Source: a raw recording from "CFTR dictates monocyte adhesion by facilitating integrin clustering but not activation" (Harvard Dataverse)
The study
The authors ask how CFTR, the channel mutated in cystic fibrosis, affects monocyte adhesion and the integrins involved. The flow-chamber recordings cover three experiment days, with or without the chemokine CCL2 and with 0, 10 or 50 uM CFTR inhibitor, to compare monocyte behaviour under flow.

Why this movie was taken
It is one field of the condition with CCL2 and no inhibitor. The monocytes' source is not recorded for this assay (human blood monocytes are used elsewhere in the study). The paper describes a chamber coated with P-selectin and ICAM-1. Greyscale is transmitted light with DIC-like relief; nothing is fluorescent, so integrins cannot be seen. Dark bands at top and bottom appear to be the channel walls. Flow runs right to left (inferred from motion); shear stress is unknown. There are 30 raw frames, 0.1 s apart (inferred rate), 0 to 2.9 s, with fixed contrast and no registration. The field is 512 x 512 px, about 0.97 um per pixel (inferred). Time since flow began is unknown and no addition during the movie is recorded. 'Adherence' names the assay, not each cell's behaviour. Cell density differs between fields, and 3 s is too short to judge lasting adhesion.

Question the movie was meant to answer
With CCL2 and no inhibitor, how do monocytes behave on the coated surface under flow, and which, if any, move or stay in place over about 3 s?

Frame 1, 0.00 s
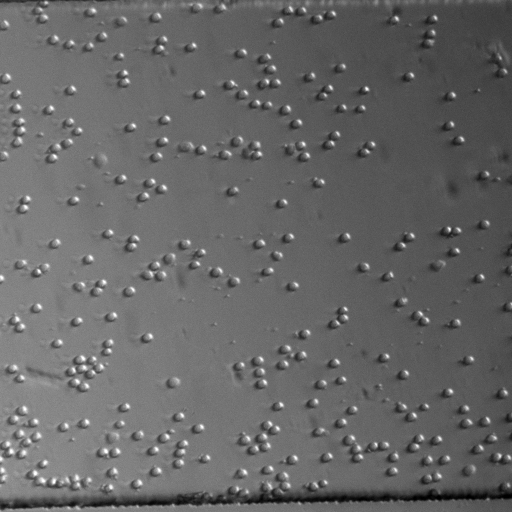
Monocytes are being filmed as fluid carries them over a surface that imitates inflamed vessel wall. In such systems, P-selectin catches passing cells through PSGL-1 with fast, short-lived bonds that allow tethering and rolling. CCL2, acting through CCR2, can then shift β2 integrins such as LFA-1, and also the β1 integrin VLA-4, toward high affinity. Only the β2 integrins have their main ligand here, ICAM-1, and binding it can turn rolling into arrest. The study asks whether CFTR, an anion channel, restrains or supports that step. This field has CCL2 and working CFTR, so it is a reference for the inhibitor conditions.

A few hundred cells already lie in nearly one focal plane, so most have probably settled on or close to the coated floor. Nearly all are round and about 10 µm across, with no obvious spreading or leading edge, as expected of cells that are rolling, newly arrested or merely sedimented. A few are broader and flatter, perhaps spreading, damaged or slightly out of focus. Many sit in pairs, short chains or a larger cluster, which could reflect capture beside already bound cells or clumping before arrival. One frame cannot separate bound cells from moving ones, and integrin state is invisible; displacement over the next frames will be the test.

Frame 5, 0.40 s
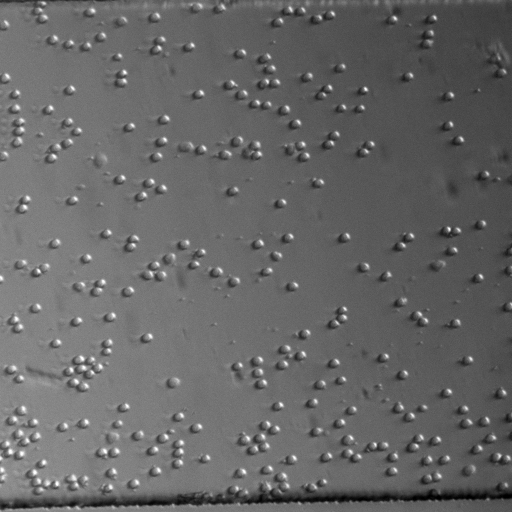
The monocytes now separate into cells that hold their place and cells that creep downstream, so most are moving along the floor rather than firmly arrested. Over 0.4 s the typical creeping cell shifts about 0.4 to 1.5 µm with the flow, roughly 1 to 4 µm/s, and fewer than one in ten exceeds 5 µm/s. Others, including the broad, flat cells, stay put, as does the surface debris, which rules out stage drift. Several cells in the chain beside the lower wall go faster, at about 10 µm/s or more. One monocyte in the lower half slides about 9 µm, slipping out from between two neighbours that hardly move.

Such slow travel is probably braked by short-lived P-selectin–PSGL-1 bonds, perhaps with integrin–ICAM-1 bonds adding drag; mouse neutrophils rolling on P-selectin alone average about 5 µm/s under strong shear (PMC4928115). Rotation is not resolved and shear is unknown, so weakly held sliding remains possible. The stationary cells may have engaged ICAM-1 through activated β2 integrins, but 0.4 s cannot tell arrest from a pause. Different speeds side by side suggest bond number varies from cell to cell.

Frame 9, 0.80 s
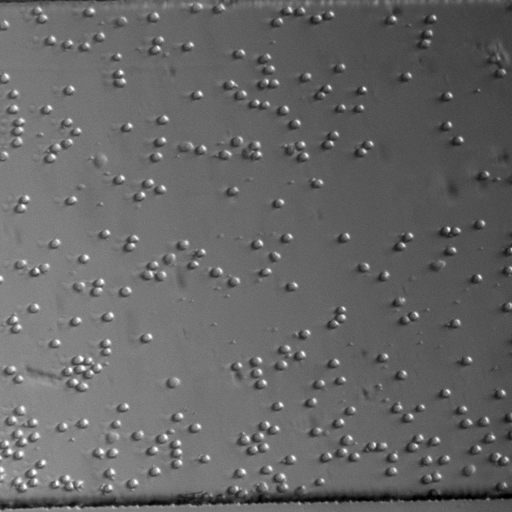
Over another 0.4 s the monocytes keep the same split: many creep downstream at roughly 1 to 4 µm/s, while others hold position, now for 0.8 s, which favours firm holding over a momentary pause without proving arrest. CCL2-activated β2 integrins on ICAM-1 could provide that hold, but so could clustered selectin bonds.

One monocyte shows how abruptly the hold can fail. Lying against a neighbour just upstream of it, it hardly moves at first, then softens in focus as it edges past, and finally jumps about 12 µm in 0.1 s, reappearing sharp on the downstream side. It probably lost its last bonds, lifted slightly while squeezing around or over the neighbour, and came back near the floor. In rolling neutrophils, a breaking membrane tether likewise lets the cell jump forward (PMC4928115).

Beside the lower wall, two cells leapfrog the chain's leading cell by 0.60 s. The one on the wall side covers about 15 µm in 0.2 s, then moves only about 1 µm by 0.80 s, so it was probably braked again on fresh bonds or in sheltered flow. Beside the upper wall another fares differently: it dims at 0.50 s, leaves a faint streak at 0.60 s and is gone, probably swept away.

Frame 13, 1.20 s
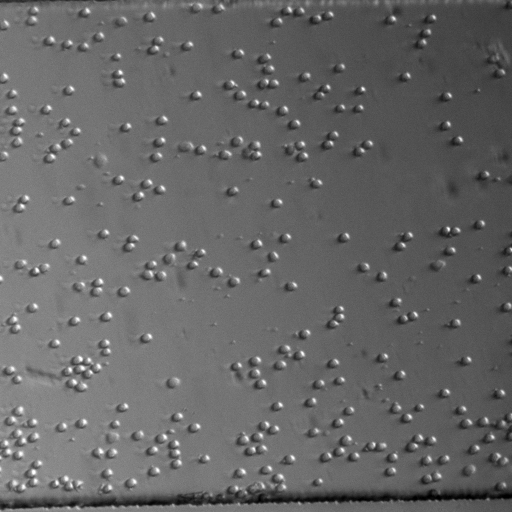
A new monocyte reaches the floor from upstream and seems to be caught at once. It is absent at 1.00 s, lies about 10 µm inside the upstream edge of the field by 1.10 s, close to a cell already there, and then moves only a couple of micrometres by 1.20 s. Slowing that sharply fits tethering: fresh P-selectin–PSGL-1 bonds probably braked it, though contact with the neighbour could have helped. One frame interval of slow travel does not show arrest.

The monocyte that jumped past its neighbour by 0.80 s moves less than 2 µm in the next 0.4 s and stays close to that neighbour, so its release ended in renewed braking. Near the upper wall, another cell works around its neighbour and shifts about 10 µm, from its upstream side to its flank. It starts slowly, softens in focus and covers most of that distance in the last 0.1 s, so the hold again fails in a step.

The other residents continue as before, many creeping about 0.4 to 1.5 µm in 0.4 s while others stay put. Cells in the large cluster creep at much the same pace, so clustering gives no clear shelter from the flow.

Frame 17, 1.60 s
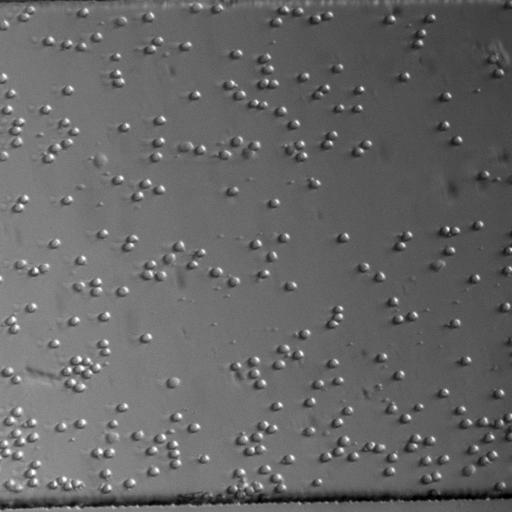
A loosely held monocyte near the upstream edge now breaks past its neighbour and then slows abruptly. It starts on the upstream side, softens in focus as it goes around, and covers nearly 20 µm at roughly 50 to 80 µm/s between 1.20 and 1.50 s. By 1.60 s it has almost stopped, just downstream and still close to the neighbour, which moved only about 2 µm. Fresh P-selectin–PSGL-1 bonds probably re-braked it, though cell contact or slower fluid in the neighbour's lee could do the same. This repeats the earlier release and slowdown, so losing hold need not mean being swept away.

The monocyte released by 0.80 s now also parts from the neighbour it came to rest against: it slides about 4 µm while that cell hardly moves, so the two were not held tightly together. In the upper middle, a round cell that had been nearly still beside a broad one vanishes between 1.50 and 1.60 s, leaving at most a dim trace. It does not reappear beside its neighbours, so it was probably swept away, a warning that a still cell is not necessarily arrested. Many other cells have held for 1.6 s, strengthening the case for firm adhesion without identifying the integrin.

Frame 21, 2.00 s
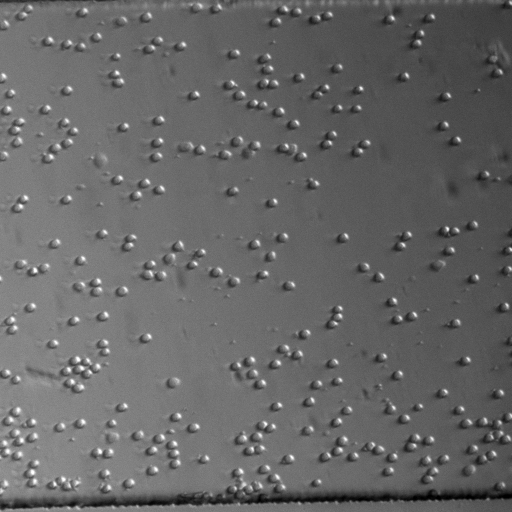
Another round monocyte in the upper middle now breaks loose and passes a broad, flat neighbour that does not move. It starts on the upstream side, merges with the broad cell's outline at 1.80 s and reappears downstream by 1.90 s, having covered about 15 µm. By 2.00 s it has nearly stopped again, close to the same neighbour. Yet another release followed by a clear slowdown suggests a repeating cycle: crowding and flow probably strip the last bonds, then fresh P-selectin–PSGL-1 bonds or the neighbour's lee brake the cell.

Near the upstream edge in the lower part of the field, a group gains a monocyte: it is absent at 1.60 s, soft in focus at 1.70 s and sharp by 1.80 s, and barely moves afterwards; bound cells and slower fluid may have helped its capture. In a pair nearby, the upstream cell begins working sideways around its partner. Many others still hold at 2.0 s, consistent with integrin–ICAM-1 adhesion but not proof of it.

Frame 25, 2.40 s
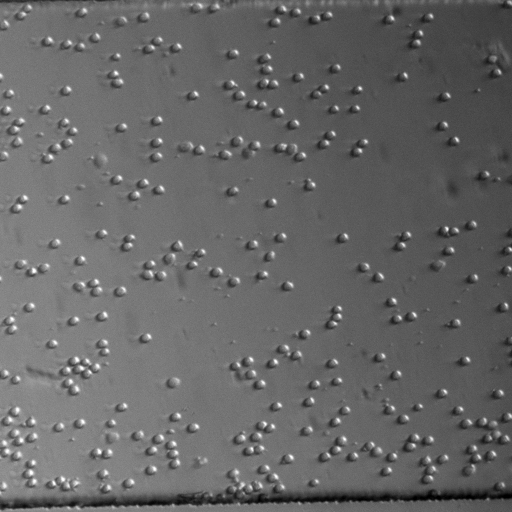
A monocyte in the lower, downstream part of the field abruptly loses its steady hold between 2.30 and 2.40 s. It had moved less than half a micrometre since 2.00 s, then softens into faint patches within one frame interval as its centre shifts a few micrometres downstream. A small stationary particle lies against its downstream side, so the flow is probably pushing the cell up or around that obstacle as its bonds give way. Full detachment is possible, and sudden cell damage is less likely. Either way, near-stillness for a few tenths of a second is not arrest.

The monocyte that passed the broad, flat cell stays near the floor, creeping about 3 µm in 0.4 s, so its slowdown was not momentary. Short-lived P-selectin–PSGL-1 bonds could brake it this way.

Near the upstream edge, the monocyte that had slowed beside its neighbour by 1.60 s slides about 6 µm farther, leaving that neighbour and coming up against the next cell downstream, so its re-braking did not become arrest. The large cluster's outermost cell shifts about 4 µm while its other members move little. Many other monocytes have now held for 2.4 s, consistent with integrin–ICAM-1 adhesion.

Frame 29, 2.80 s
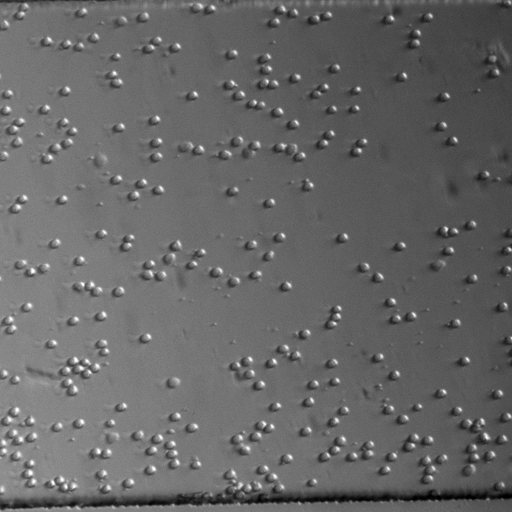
A monocyte in the upstream half of the field now breaks free and is swept away, giving a glimpse of how fast the unbraked flow is. It lies against a neighbour at 2.40 s. At 2.50 s only a dim ghost remains, with a faint streak running about 55 µm downstream, and by 2.60 s it is gone, while its neighbour does not move. It had itself hardly moved before, so its last bonds probably failed with little warning. If that streak is its path during one exposure, it travelled at several hundred µm/s. The monocytes creeping at about 1 to 5 µm/s are therefore probably strongly braked, by P-selectin–PSGL-1 bonds with or without integrins.

The monocyte that softened against a surface particle is sharp again by 2.50 s, about 8 µm from where it stood and now beside the particle, and then moves only about 1 µm by 2.80 s, so it slipped around the obstacle and was held again.

Near the upstream edge, two monocytes press onto downstream neighbours until their outlines overlap, and stay there, so bound cells can obstruct moving ones. In the lower part of the field, a third blurs at 2.70 s as it starts past its neighbour. Many others have held for 2.8 s, consistent with integrin–ICAM-1 adhesion but too short to prove it.

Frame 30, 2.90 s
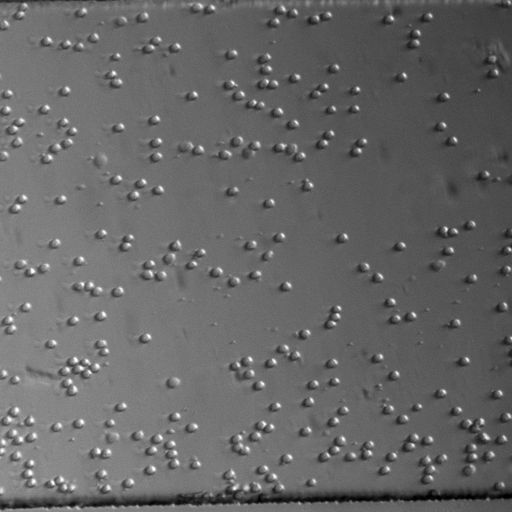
The monocyte that began passing its neighbour in the lower part of the field now comes out on the downstream side, repeating the release pattern seen earlier. At 2.80 s the two overlap as one broad, soft outline; by 2.90 s there are two distinct round cells, the moving one about 6 µm downstream of the other, which stays put. It lay just upstream of that neighbour at 2.60 s, so it has covered about 20 µm in 0.3 s. It probably lost its last bonds under flow while squeezing past, and it now lies against the next cell downstream. The movie ends before showing whether contact or fresh P-selectin–PSGL-1 bonds hold it.

Elsewhere most monocytes move only a few tenths of a micrometre or less, as expected for 0.1 s of slow creep. Over 2.9 s, with CCL2 and working CFTR, the population therefore spans held, creeping, abruptly released and newly caught cells: about a fifth of the tracked cells hold throughout, and most of the rest creep. The held ones fit β2 integrin–ICAM-1 adhesion, but selectin bonds alone remain possible, and CFTR's part requires the inhibitor fields.

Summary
Monocytes in flow are probably caught by brief P-selectin–PSGL-1 bonds. CCL2 can then activate β2 integrins, which bind ICAM-1 and can stop the cell. At 0.00 s a few hundred cells already lie near the floor, so most capture happened before filming. From 0.40 s the cells show a wide range of motion: most creep downstream at about 1 to 5 µm/s, while about a fifth stay put to 2.90 s.

Several cells break this pattern. Some slip past a neighbour in a sudden jump (0.60, 0.80, 1.20 to 1.50, 1.90, 2.90 s), and at least four then slow sharply, probably on new bonds or in sheltered flow. New cells settle at 1.10 s and about 1.70 s. Three are probably swept away (by 0.60, 1.60 and 2.60 s), while another briefly blurs at 2.40 s as it slips around a surface particle. Crowded cells obstruct and redirect one another. Bonds, CCL2 signalling and CFTR activity are never seen directly.

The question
The movie answers this partly. Comparing 0.00 with 2.90 s shows that both behaviours coexist: about half the cells shift 5 to 13 µm downstream, while roughly a quarter, including most of the broad, flat ones, hold to within 2 µm. The intermediate frames show slow creep interrupted by occasional release, arrival and loss. Creep suggests adhesive braking, but rotation is unresolved, so rolling and sliding cannot be separated.

This field should not stand for its condition. In two other CCL2 fields without inhibitor, at least 95% of cells hold although the few movers all go downstream, whereas two fields without CCL2 creep much as this one does. Local shear, timing or cell density could explain the difference. Three seconds does not prove lasting arrest, and neither the integrin nor the effect of CCL2 or CFTR can be judged from this field. In neutrophils, P-selectin binding alone can activate β2 integrins locally within a second (PMC9692129).

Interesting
1. Monocytes beside bound neighbours may undergo release and re-braking. Contact could strip bonds and lift a cell, and the neighbour's wake or cell-to-cell PSGL-1–L-selectin bonds could then catch it. I am confident of the sequence in at least four cases, not of the cause; cells with and without close neighbours creep equally fast, so contact seems to matter for the jumps rather than the steady motion. Test: faster imaging at low and high cell density, with L-selectin or PSGL-1 blocked.

2. Individual monocytes often keep their own pace: some creep at about 4 µm/s throughout while others hold throughout, and nearly all cells that held in the first half also held in the second. This could reflect lasting differences in receptor number or integrin activation, or patchy coating. Confidence is good for the persistence of holding, low for the cause. Test: track for minutes, then stain the same cells for PSGL-1, CCR2 and active β2 integrin, and map the coating.

3. Broad, low-relief cells hardly move while round cells pass them. They may be spreading after integrin engagement, or be damaged cells stuck nonspecifically. I am fairly sure they hold, unsure why. Test: a viability dye, interference reflection imaging of contact area, and β2 blockade or EDTA.

